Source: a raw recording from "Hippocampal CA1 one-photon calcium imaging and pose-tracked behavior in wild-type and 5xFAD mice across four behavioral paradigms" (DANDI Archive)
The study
A collection of 201 one-photon miniscope sessions from 47 mice, made for asking how hippocampal CA1 cells represent place, movement, objects and context across days, genotypes (wild type, 5xFAD) and treatments (saline, MK-801).

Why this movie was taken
It is one recording of many, not chosen for its content. A 12-month-old wild-type female freely explores a round 98 cm open field on day 3 of 3, one day after the NMDA-receptor blocker MK-801 (0.3 mg/kg); no injection today. Dorsal CA1 is filmed through a GRIN lens; GCaMP6s brightens as calcium rises in active neurons. Left: fluorescence, fixed contrast. Right: local dF/F above each pixel's 30th percentile in the clip, diffuse background subtracted, smoothed, dim pixels damped, black 0 to white +25.5%; field-wide changes show only on the left. The clip lasts 59.43 s, from 485 s into the session; 178 frames, each averaging 10 camera frames (about 0.34 s), so fast events are blurred. Pixels 2.15 µm. The video was motion-corrected by the authors; lossy compression leaves blocky texture. Behaviour is not visible: the mouse was by the wall throughout, at 0-3 cm/s until about 50 s, then 11-18 cm/s.

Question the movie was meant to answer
Where and when does local CA1 fluorescence change, and does it differ between slow and faster movement?

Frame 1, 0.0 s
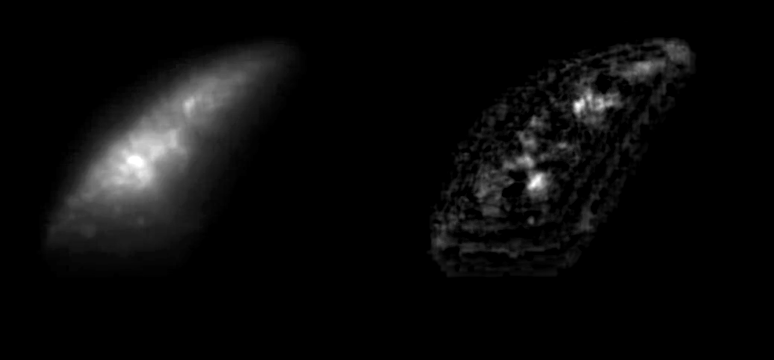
Dorsal CA1 is a thin sheet of densely packed pyramidal cells, driven by CA3 and entorhinal input and restrained by local interneurons. When a pyramidal cell fires, especially in bursts, calcium enters through voltage-gated channels and GCaMP6s brightens within a few hundred milliseconds, then fades over a second or more, so a signal can outlast its spikes. The CAG promoter also labels interneurons, but those often lack discrete calcium transients [PMC10808551], so compact foci are probably mainly pyramidal cells. In other work, place cells fire in theta-organised sequences during running, whereas during rest small groups are recruited in sharp-wave ripples. This clip probes whether activity changes between slow and faster movement; MK-801 given a day earlier should be largely cleared, though lasting effects on plasticity are possible.

The mouse is now nearly still by the wall, and local activity is sparse. One strong focus lies just beside the region's brightest resting patch, and a cluster of foci lies farther along the CA1 band; weaker foci lie between them, while most tissue stays near baseline. The resting patch itself probably reflects dense labelling or good optical access rather than continuous firing. With one-photon blur, each focus may combine several somata and out-of-focus dendrites. These cells probably fired recently, but one frame cannot show whether their calcium is rising or decaying.

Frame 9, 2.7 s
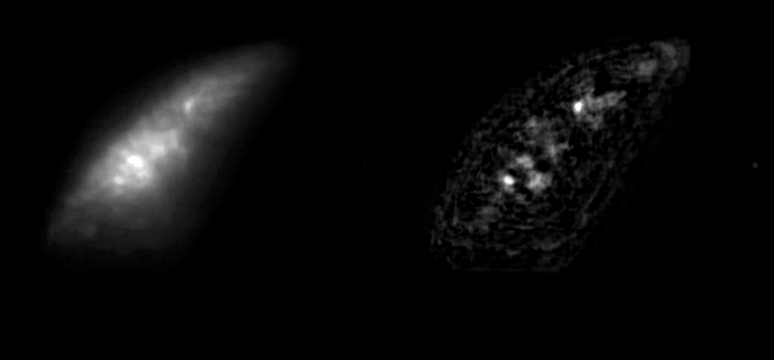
CA1 activity is passing between small groups of cells while the mouse stays slow. The focus beside the resting patch, strong at the start, dims gradually over the 2.7 s. It was therefore probably already past its peak, with GCaMP6s reporting calcium being cleared after earlier spikes. On the patch's opposite side, a compact focus emerges between 1.7 and 2.4 s and is brighter still at 2.7 s, visible in raw fluorescence too. This fast rise and small size suggest a new burst in one cell or a few neighbours.

Farther along the band, the cluster resolves into one compact focus that strengthens by about 1 s and stays bright while its neighbours fade. Repeated firing could sustain it, though slow indicator decay also contributes.

The onsets are staggered, so this is not one synchronous population event. Ripple recruitment, local place-related firing or spontaneous bursts remain possible; calcium at this time resolution cannot separate them.

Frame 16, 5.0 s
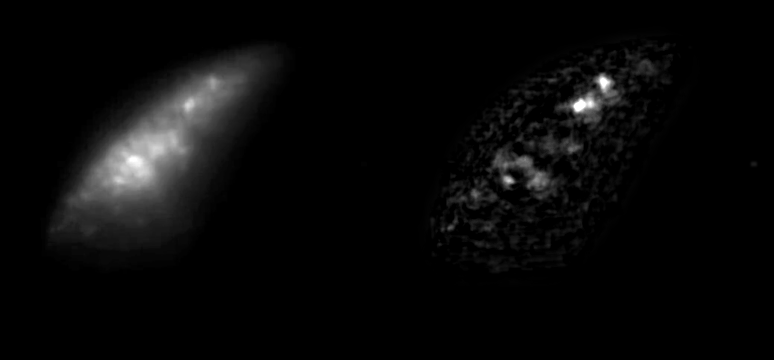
CA1 activity is shifting toward the far group along the band while the mouse remains slow. The already active focus there grows brighter and broader between 3.4 and 4.0 s instead of decaying, which supports renewed firing over slow GCaMP6s decay alone. A second focus beyond it appears at 4.0 s, is strong by 4.4 s and stays bright, and it is now distinct in raw fluorescence too. By 5.0 s a smaller spot has also brightened directly beside the first, probably a neighbouring cell, though a process of the same cell is possible.

Beside the resting patch, the compact focus that flared earlier fades gradually from about 3 s, as expected when spiking stops and calcium is cleared.

The nearby cells may share excitatory input or a local release from inhibition, but their onsets are staggered over about a second. A single ripple, typically lasting around a tenth of a second in other work, would not readily explain the whole sequence; several ripples or independent bursts could.

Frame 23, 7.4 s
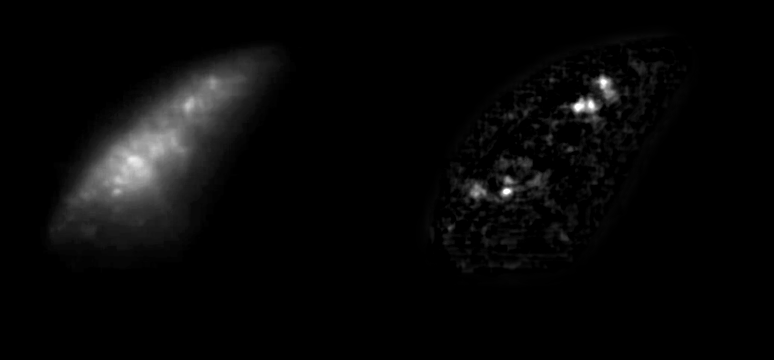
CA1 recruits another cell, or a very tight cluster, beside the resting patch while the mouse is still slow. A compact focus appears next to the earlier, fading one at 5.7 s, is bright by 6.0 s and stays strong to 7.4 s, when it is also distinct in raw fluorescence. The rise over a few hundred milliseconds fits a spike burst, with continued firing or slow GCaMP6s decay holding it up. Its neighbour keeps dimming, so the two are probably separate cells. A broader, weaker signal farther out rises from about 5.4 s and may come from out-of-focus cells.

In the far group, the small neighbour brightens until it nearly matches the first focus by 6.7 s, while the outermost focus slowly declines. These differing time courses favour separate cells over one cell's process. Diffuse signal around the patch and between the groups also fades, so activity becomes concentrated in a few foci. Staggered onsets still argue against one shared event.

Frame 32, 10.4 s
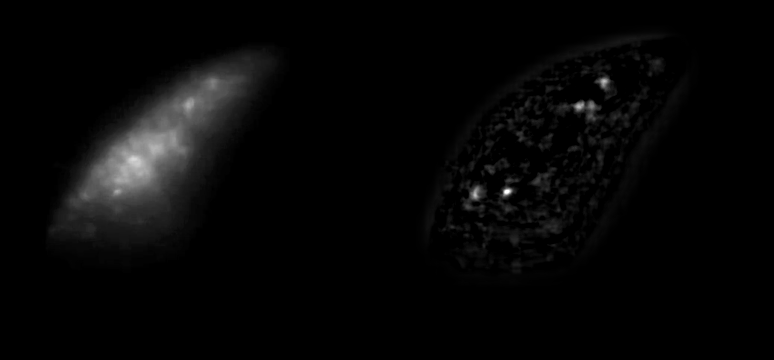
The far CA1 group is quieting while one cell, or a tight cluster, beside the resting patch stays active, with the mouse still slow. The paired far foci fade together from about 8 to 10 s, and the outermost one continues its slower decline. Firing has probably tapered off, leaving calcium to be pumped out and GCaMP6s to relax. Their shared fall need not mean shared input, since similar clearance would produce it too.

The whole field has also dimmed, raw fluorescence falling by more than a fifth since 4 s. This diffuse signal mixes neuropil and out-of-focus cells, so background population activity has probably subsided as well; blood absorption could contribute. It changed without faster movement.

By contrast, the compact focus that rose at about 6 s is still bright at 10.4 s. More than four seconds without a clear decay favours repeated spiking over one burst and slow indicator kinetics. Its earlier neighbour has almost returned to baseline, further evidence that they are separate cells.

The broader signal farther out tightens and brightens modestly by 9.4 s and persists, so it probably includes a nearby active cell. No strong new focus appears, so activity remains sparse and is not spreading as a population event.

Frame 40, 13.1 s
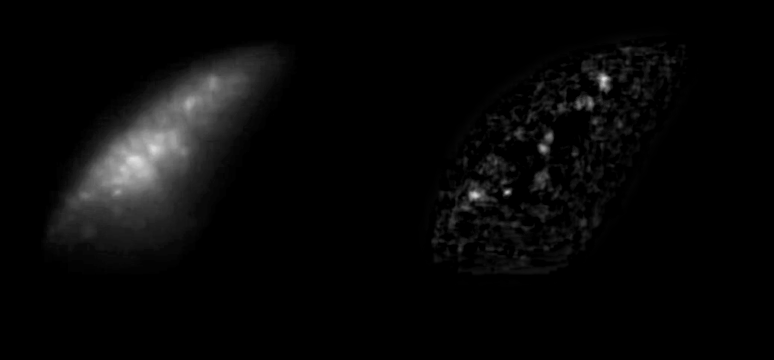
CA1 recruits two adjacent cells, or two tight clusters, midway between the resting patch and the far group, while the mouse stays slow. Both foci are absent at 10.7 s and present by 11.4 s, then persist. The upper is slightly stronger at first and the lower from 11.8 s, which favours separate cells over one blurred source.

Around the same time, the outermost far focus reverses its decline, growing brighter and broader by 11.4 s, so its cells have probably fired again. The broader focus beyond the patch also strengthens modestly by about 12 s. These near-coincident rises, with a mild, diffuse increase in raw fluorescence, suggest a loosely shared excitatory drive, perhaps one or more ripples. A small focus shift or blood-flow change could explain the diffuse part, but less readily the compact new pair.

Meanwhile, the long-lasting compact focus dims steadily, so its firing has probably slackened. Recruitment therefore remains selective, with the active set changing rather than all cells rising together.

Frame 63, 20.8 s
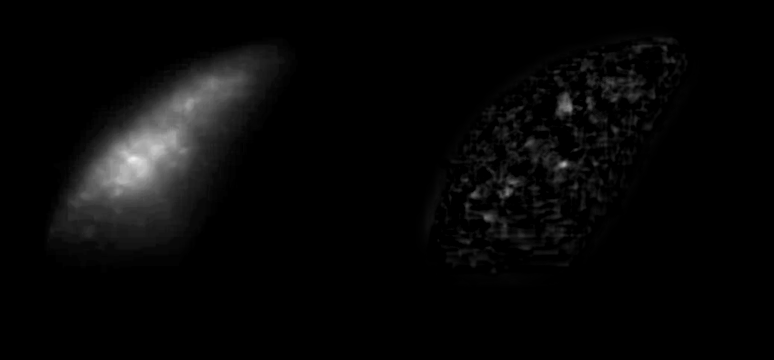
CA1 hands activity on to other small groups while the mouse stays slow, and no population-wide burst appears. In the midway pair, the upper cell fades by 14.4 s while the lower stays active and a third focus appears just beyond it, in line with the pair. Neighbouring foci hold their positions, so tissue motion is an unlikely cause. All three largely fade by about 17 s, leaving weak diffuse signal, as expected if spiking stopped and calcium was cleared.

The focus beyond the patch stays bright until about 18 s, probably through renewed firing, then declines. As it does, a modest focus comes on at 18.1 s nearby in the dimmer tissue and slowly wanes, probably a different cell. The long-lasting compact focus, lost by 16.8 s, returns weakly from about 19 s beside a broader signal, suggesting the same cell and a neighbour fired again.

The outermost far signal spreads into a streak before fading; a small focus change or compression may contribute. A compact midway focus rises at about 20 s and a broad one in the nearer far group at about 20.5 s. These successive onsets again look like small groups taking turns.

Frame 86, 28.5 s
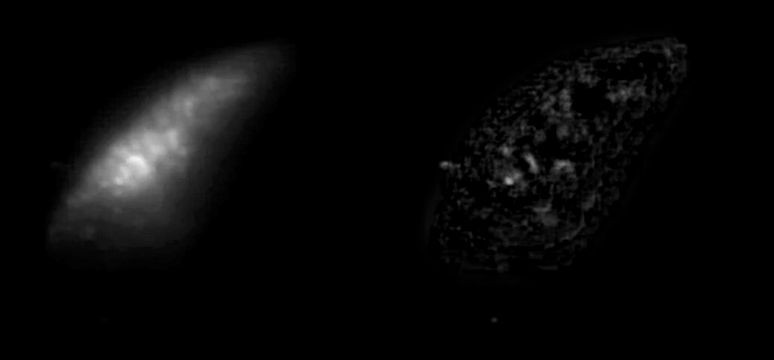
CA1 keeps passing activity between small groups while the mouse stays slow. Beside the resting patch, a compact focus absent at 22.2 s is the strongest signal by 23.5 s, consistent with a new spike burst. It sits where a compact focus flared at about 2.5 s, so the same cell or tight cluster has probably fired again some 20 s later. It dims only gradually and is still visible at 28.5 s, so some continued firing probably supplements slow GCaMP6s decay.

The compact midway focus seen at 20.8 s had faded by 22.2 s. Weak, diffuse signal returns there by 25.9 s, and a bright focus peaks at the same place by 26.9 s, then falls by 28.5 s. The same cell or cluster has probably fired again, briefly.

The broad far signal rises by 22.2 s and wanes after 23.5 s, while the nearer far focus lingers weakly. These separate time courses argue against one shared event. An elongated focus between the patch-side and midway foci comes on between 27.5 and 27.9 s and persists. Fine detail does not change then, so local activity, perhaps in a few adjoining cells or a process, is likelier than a focus shift.

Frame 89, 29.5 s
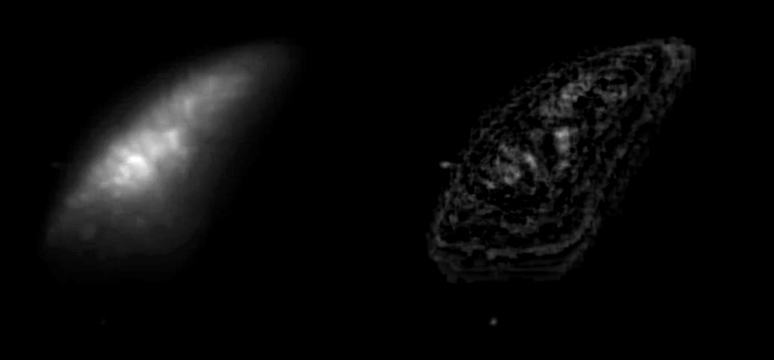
CA1 activity moves to a new small group between the midway focus and the far group while the mouse stays slow. A focus barely present at 28.5 s is distinct by 28.9 s and holds through 29.5 s, as expected from a spike burst in one cell or tight cluster. By 29.5 s its signal extends toward the midway focus, so an adjacent cell may have joined, though a process or blur could produce the same shape. The midway focus keeps fading after its brief peak, and the patch-side focus loses its compact core, consistent with calcium clearance after firing slackens.

The elongated focus persists in place for the whole second, so it is not single-frame flicker.

Raw fluorescence rises by about 13% across the whole field in this second, although the mouse is no faster. Fine structure keeps its absolute contrast while diffuse light is added on top, so loss of focus alone is an unlikely cause. Shared neuropil and out-of-focus cell activity is a reasonable reading, but a change in blood absorption or stray light is not excluded. The contour-like bands spreading through the dim margins belong to this field-wide change, not to local firing.

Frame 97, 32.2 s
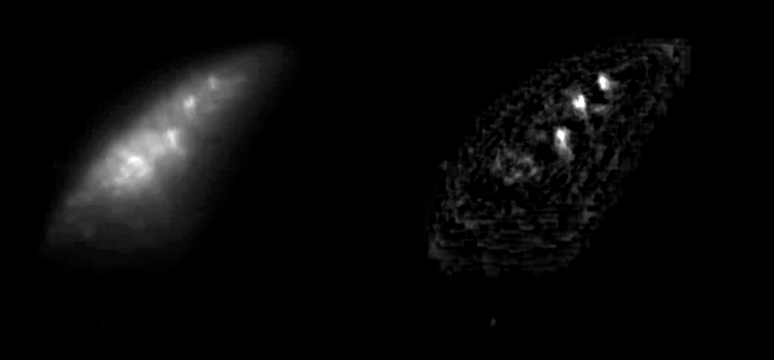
CA1 now recruits two far-group cells, or tight clusters, together while the mouse stays slow. At 29.9 s their area carries only diffuse signal; both are compact by 30.2 s and bright by 30.6 s, when they are distinct in raw fluorescence. That abrupt rise fits spike bursts, and onsets no more than about one averaged frame apart are the closest to coincident firing so far. A common CA3 volley or ripple could drive both, but averaging hides their true order. The outermost lies exactly where a far focus rose at 4 s, so the same cells have probably fired again.

The small group recruited at 28.9-29.5 s, between these cells and the resting patch, was already active. It persists as a two-part focus and brightens sharply at 31.2-31.6 s, mainly in its part nearer the far group. One ripple would not readily explain an onset before the far cells and a second rise a second after them. Both far foci remain bright at 32.2 s, consistent with slow GCaMP6s decay plus some continued firing.

The field-wide rise peaks at 29.9 s and subsides by about a tenth while the foci persist, so diffuse background does not account for them.

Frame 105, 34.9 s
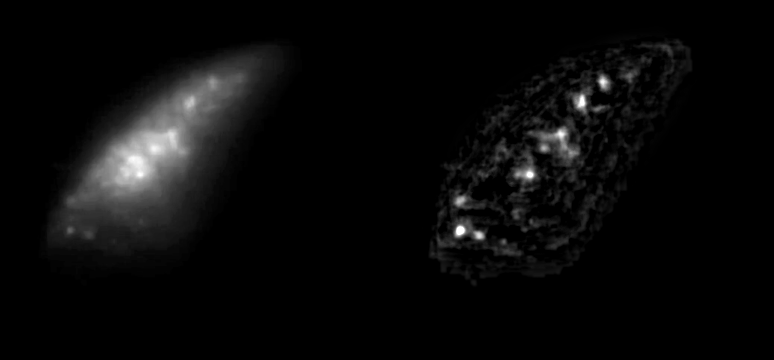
CA1 recruits cells across much of the imaged band almost together while the mouse stays slow, the broadest activation so far. Until 33.9 s, activity is mainly the two far cells and the two-part focus, all slowly waning as calcium clears. By 34.6 s, a compact patch-side focus and two foci at the band's opposite, dimmer end have brightened; one of these was already faintly rising at 33.9 s. The signal around the two-part focus also spreads sideways. By 34.9 s, another end focus and a small midway one join, and the end foci are distinct in raw fluorescence.

Recruitment of separated cells within about a second suggests a shared excitatory volley, perhaps one ripple or a short series, though the timing cannot establish this. Raw detail sharpens too, so a focus change may contribute, but the far foci dim slightly as the new ones rise, which favours selective firing. Most tissue remains near baseline, so even this event involves a minority of cells.

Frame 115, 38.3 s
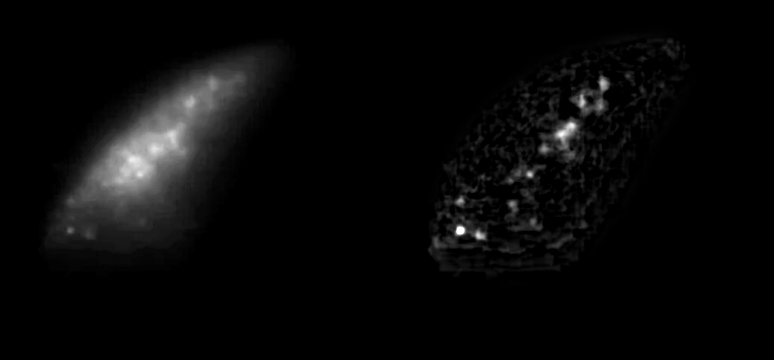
The broad CA1 activation now breaks up, with some cells falling silent while a few others join. The patch-side focus peaks at about 35.3-35.9 s and has dimmed by about a third by 38.3 s, and the nearer far focus also fades, consistent with firing slackening and calcium being cleared. The brightest cell at the dim end looks unchanged only because the local signal is at the display limit. In raw fluorescence it peaks at about 35.5 s and has lost about 15% by 38.3 s, alongside its immediate neighbour, which has lost about 20%. Both probably fired a strong burst at about 34.9 s; their slow fall suggests further, weakening firing and not an undiminished train.

Late recruits appear beside cells that were already active. A focus next to the far pair emerges by 35.9 s, and another just beyond the two-part focus rises over 35.6-36.6 s; both persist, and the sideways signal around the latter fades. A weak focus between the patch and the dim end follows by 37.3 s. One ripple would not readily explain onsets spread over more than two seconds; several ripples, or local recruitment after a shared volley, could.

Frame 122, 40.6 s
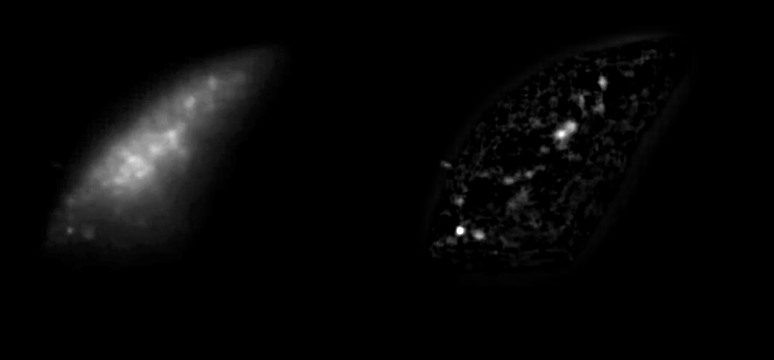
Most of the recently recruited CA1 cells are quieting while a few remain active, with the mouse still slow. In the two-part focus, the part nearer the resting patch dips slightly, then brightens between 38.9 and 39.6 s and stays bright, while its partner gradually dims. This divergence supports two separate cells or clusters, one of which has probably fired again. Around it, the late recruit near the far pair fades, and the far group declines until mainly its outermost focus is left, consistent with calcium clearance.

Beside the patch, the compact core dims further as an adjacent focus rises modestly by 39.6 s and then wanes. The brightest dim-end cell still stands out, but its raw signal has now fallen by about a quarter from its peak and its neighbour's by about 40%. A decline this gradual is slower than the fall after a single brief burst would be expected to be, so firing is probably tapering off.

The small focus between the patch and the dim end gives way to a broad, weak signal by 40.0 s, perhaps neuropil or deeper cells. Fine detail does not soften meanwhile, so a focus shift is an unlikely explanation for the spread or the fading.

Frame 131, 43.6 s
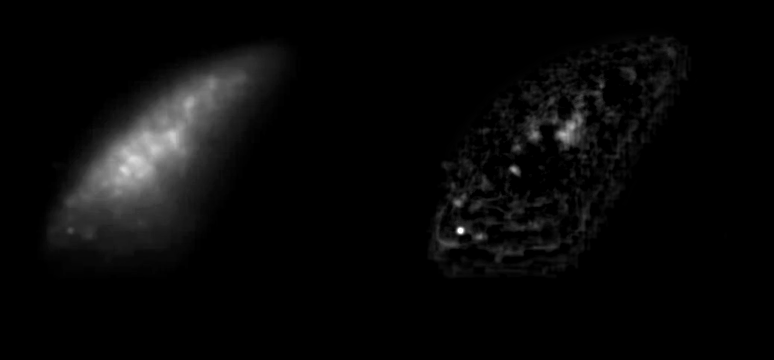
The active CA1 set turns over again while the mouse stays slow: most cells from the broad activation lose their calcium signal, and a small patch-side group comes on. The outermost far focus fades away by 43.6 s. In the two-part focus, the part nearer the patch dims until its partner matches or exceeds it by about 43 s, so its renewed firing was probably brief.

Beside the patch, one weak focus emerges at about 42 s and another by 42.6 s, while the pair of foci there at 40.6 s fades. The first is compact and brighter at 43.6 s, as expected from a modest spike burst.

The brightest dim-end cell remains conspicuous but has fallen to about half its peak raw signal, eight seconds after that peak, and its neighbour has fallen slightly further. The two have declined roughly in parallel, so one cell has not simply kept firing while the other stopped.

Raw fluorescence rises by nearly a fifth across the field from its low at 41.3 s, bands fill the dim margins and the two-part focus broadens. Fine structure keeps its absolute contrast, so added diffuse light from neuropil and out-of-focus cells is likelier than loss of focus; blood absorption remains possible.

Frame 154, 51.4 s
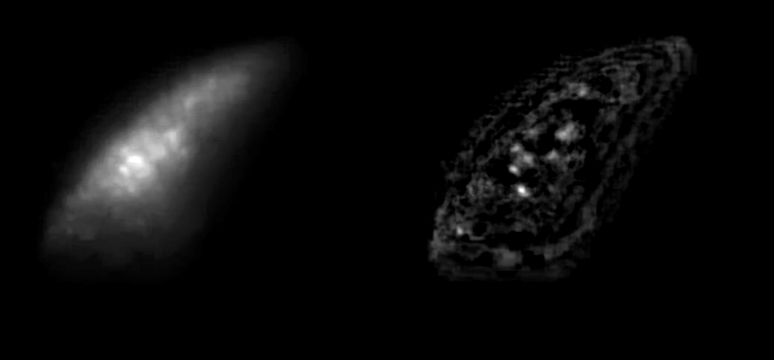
CA1 settles into a few slowly fading groups until about 50 s, then a different patch-side set comes on and the whole field brightens as the mouse speeds up. The dim-end cell keeps declining, from about half its peak raw signal to about a quarter by 50 s, as firing tapers off and calcium is cleared. Next to the two-part focus, a band of signal appears by 45.0 s and is led by a compact core at 46.3 s, probably another cell or cluster, before it fades slowly.

By 51.0 s a compact focus absent at 50.4 s has appeared beside the patch-side pair, and by 51.4 s it is the strongest signal; the pair also brightens and a weaker far focus rises. Running-related theta drive or place input could recruit these cells, but one transition cannot show that.

Raw fluorescence rises by about a fifth across all tissue between 50.4 and 51.4 s. Fine structure is not lost but overlaid by diffuse light, so defocus alone is unlikely. Shared neuropil input and speed-driven interneurons [PMC10808551] could produce it. Vessel changes shift activity-independent fluorescence by only about 1% at locomotion onset in mouse cortex under two-photon imaging [PMC12119086], far less than here, though one-photon imaging could differ.

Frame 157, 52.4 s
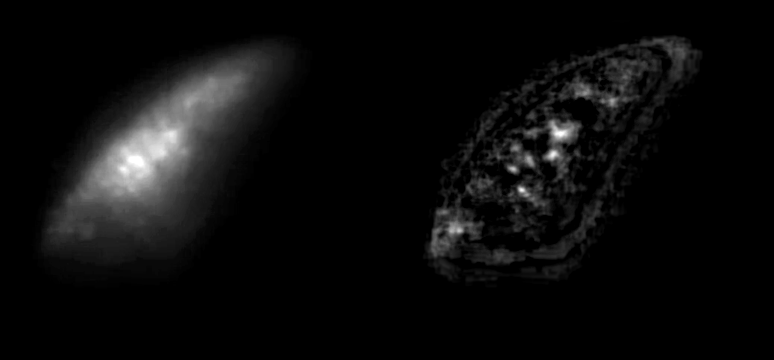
CA1 shifts its leading activity from the patch-side group toward midway cells as the mouse moves faster, while the field keeps brightening. Two neighbouring midway sites, the two-part focus and the core beside it that came on at 45-46 s, had been fading and now fire again. The smaller, that core, brightens clearly by 51.7 s and stays bright. The broader one, the two-part focus, rises mainly from 52.0 s and is the strongest signal by 52.4 s, with a local rise in raw fluorescence. Their staggered rises favour separate cells or clusters, the broad one probably combining several somata or out-of-focus processes.

The compact focus that led at 51.4 s dims modestly, as do its patch-side neighbours, consistent with firing slackening while GCaMP6s decays slowly.

Raw fluorescence is now nearly 30% above its level at 50 s, so the population signal as a whole has risen with movement. At the dim end, a small focus strengthens within a haze reaching the tissue margin; local firing could explain the core, while the haze belongs to the field-wide rise. Sequential place-related firing is possible, but group turnover also occurred while slow; the field-wide rise is larger than any slow-period rise so far.

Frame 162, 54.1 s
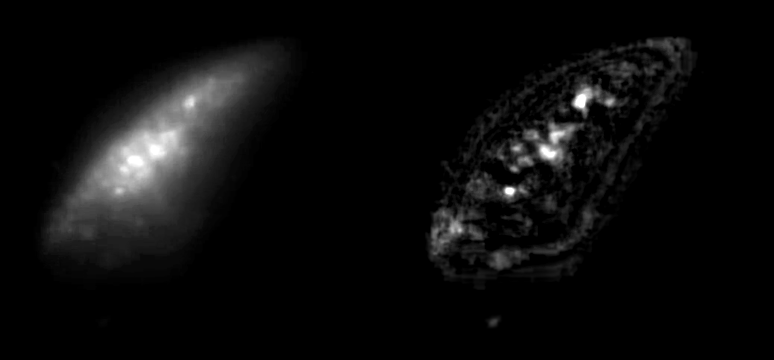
CA1 recruits compact cells or tight clusters in three groups, one after another, as the mouse moves faster. The smaller midway focus brightens and broadens by 53.1 s and overtakes its larger neighbour, which dims modestly, supporting separate sources. Beside the patch, a compact focus appears at 53.1 s immediately next to the earlier fading one; both are briefly visible together, so one cell has not simply shifted position. It is strong by 53.4 s and holds. In the far group, weak diffuse signal gains a compact core at 53.4 s, bright by 53.7 s and distinct in raw fluorescence. These rises fit new spike bursts, with slow GCaMP6s decay or continued firing maintaining the signal.

Onsets spread over roughly a second fit place-related firing along the path better than a single shared volley, but position is unknown and similar staggering occurred while slow. Raw detail also sharpens and the dim-end haze weakens slightly, so refocusing may exaggerate contrast, but explains the separately timed rises poorly.

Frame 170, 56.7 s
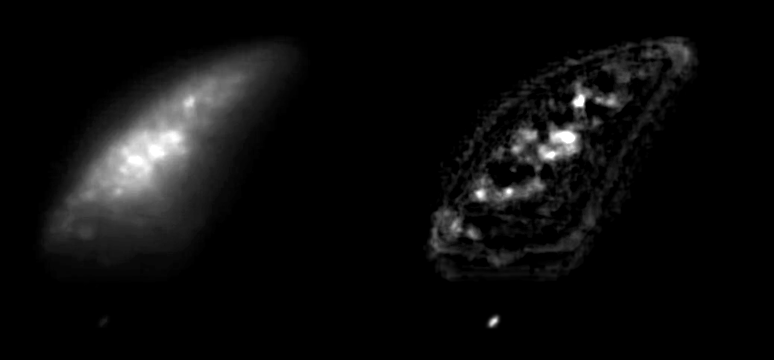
CA1 keeps its three active groups but changes which cells lead them, and recruitment is widening as the mouse moves faster. In the broader midway focus, a core strengthens from 54.7 s, is bright by 55.1 s and leads by 56.4 s, with a matching rise in raw fluorescence. It lies on the far side of the earlier, weaker peak while the neighbouring focus stays in place, so an adjacent cell or cluster has probably fired.

Beside the patch, the compact focus dims steadily, consistent with calcium clearance. Farther toward the dim end, a diffuse area gains a small core by 55.4 s, brighter at 56.7 s, probably another cell firing; it lies at, or within about 10 µm of, the site active from 5 to 18 s. The far focus shrinks but stays bright for about three seconds, so some continued firing is likely.

Staggered rises could reflect place-related input along the path, and turnover of this kind also occurred while slow. The extent is different: tissue with a strong local rise now exceeds that in the broad slow-period activation, and raw fluorescence stays about a third above its level at 50 s. Residual field-wide brightening may inflate the local area somewhat.

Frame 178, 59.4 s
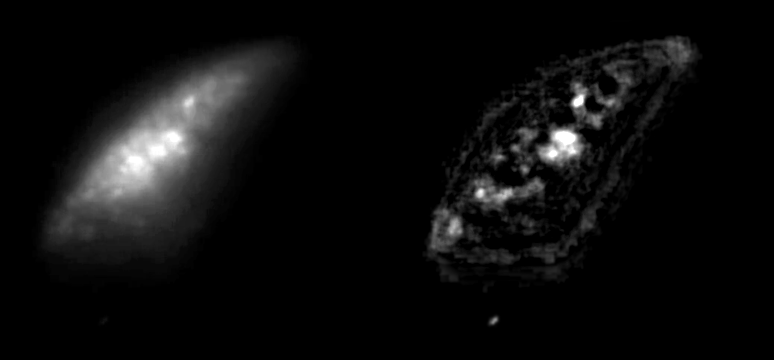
CA1 sustains its midway activity while the mouse moves faster, as the compact patch-side focus falls away. That focus loses its core between 57.1 and 58.4 s, leaving only diffuse signal, as expected once spiking stops and calcium is cleared. The focus toward the dim end dims only slightly, and the far focus stays bright for over five seconds, so some renewed firing in each is likely.

The leading midway cell or cluster holds its strength, and by 59.1 s signal fills the gap to its smaller neighbour. Added cells or neuropil could produce this, but raw detail softens then, so defocus may contribute. The same applies to the modest rise at the dim end at 59.4 s, after a small focus nearby faded.

Across the clip, small groups turn over in both states. The most tightly clustered onsets came while slow, at about 34.5 s, but strong local signal covers most tissue now, about 8-9% against 5.5% at the slow-period peak, and raw fluorescence stays about a third above its level at 50 s. Activity and movement therefore rise together here, but one short faster bout without position data cannot show that speed causes it or that place is coded.

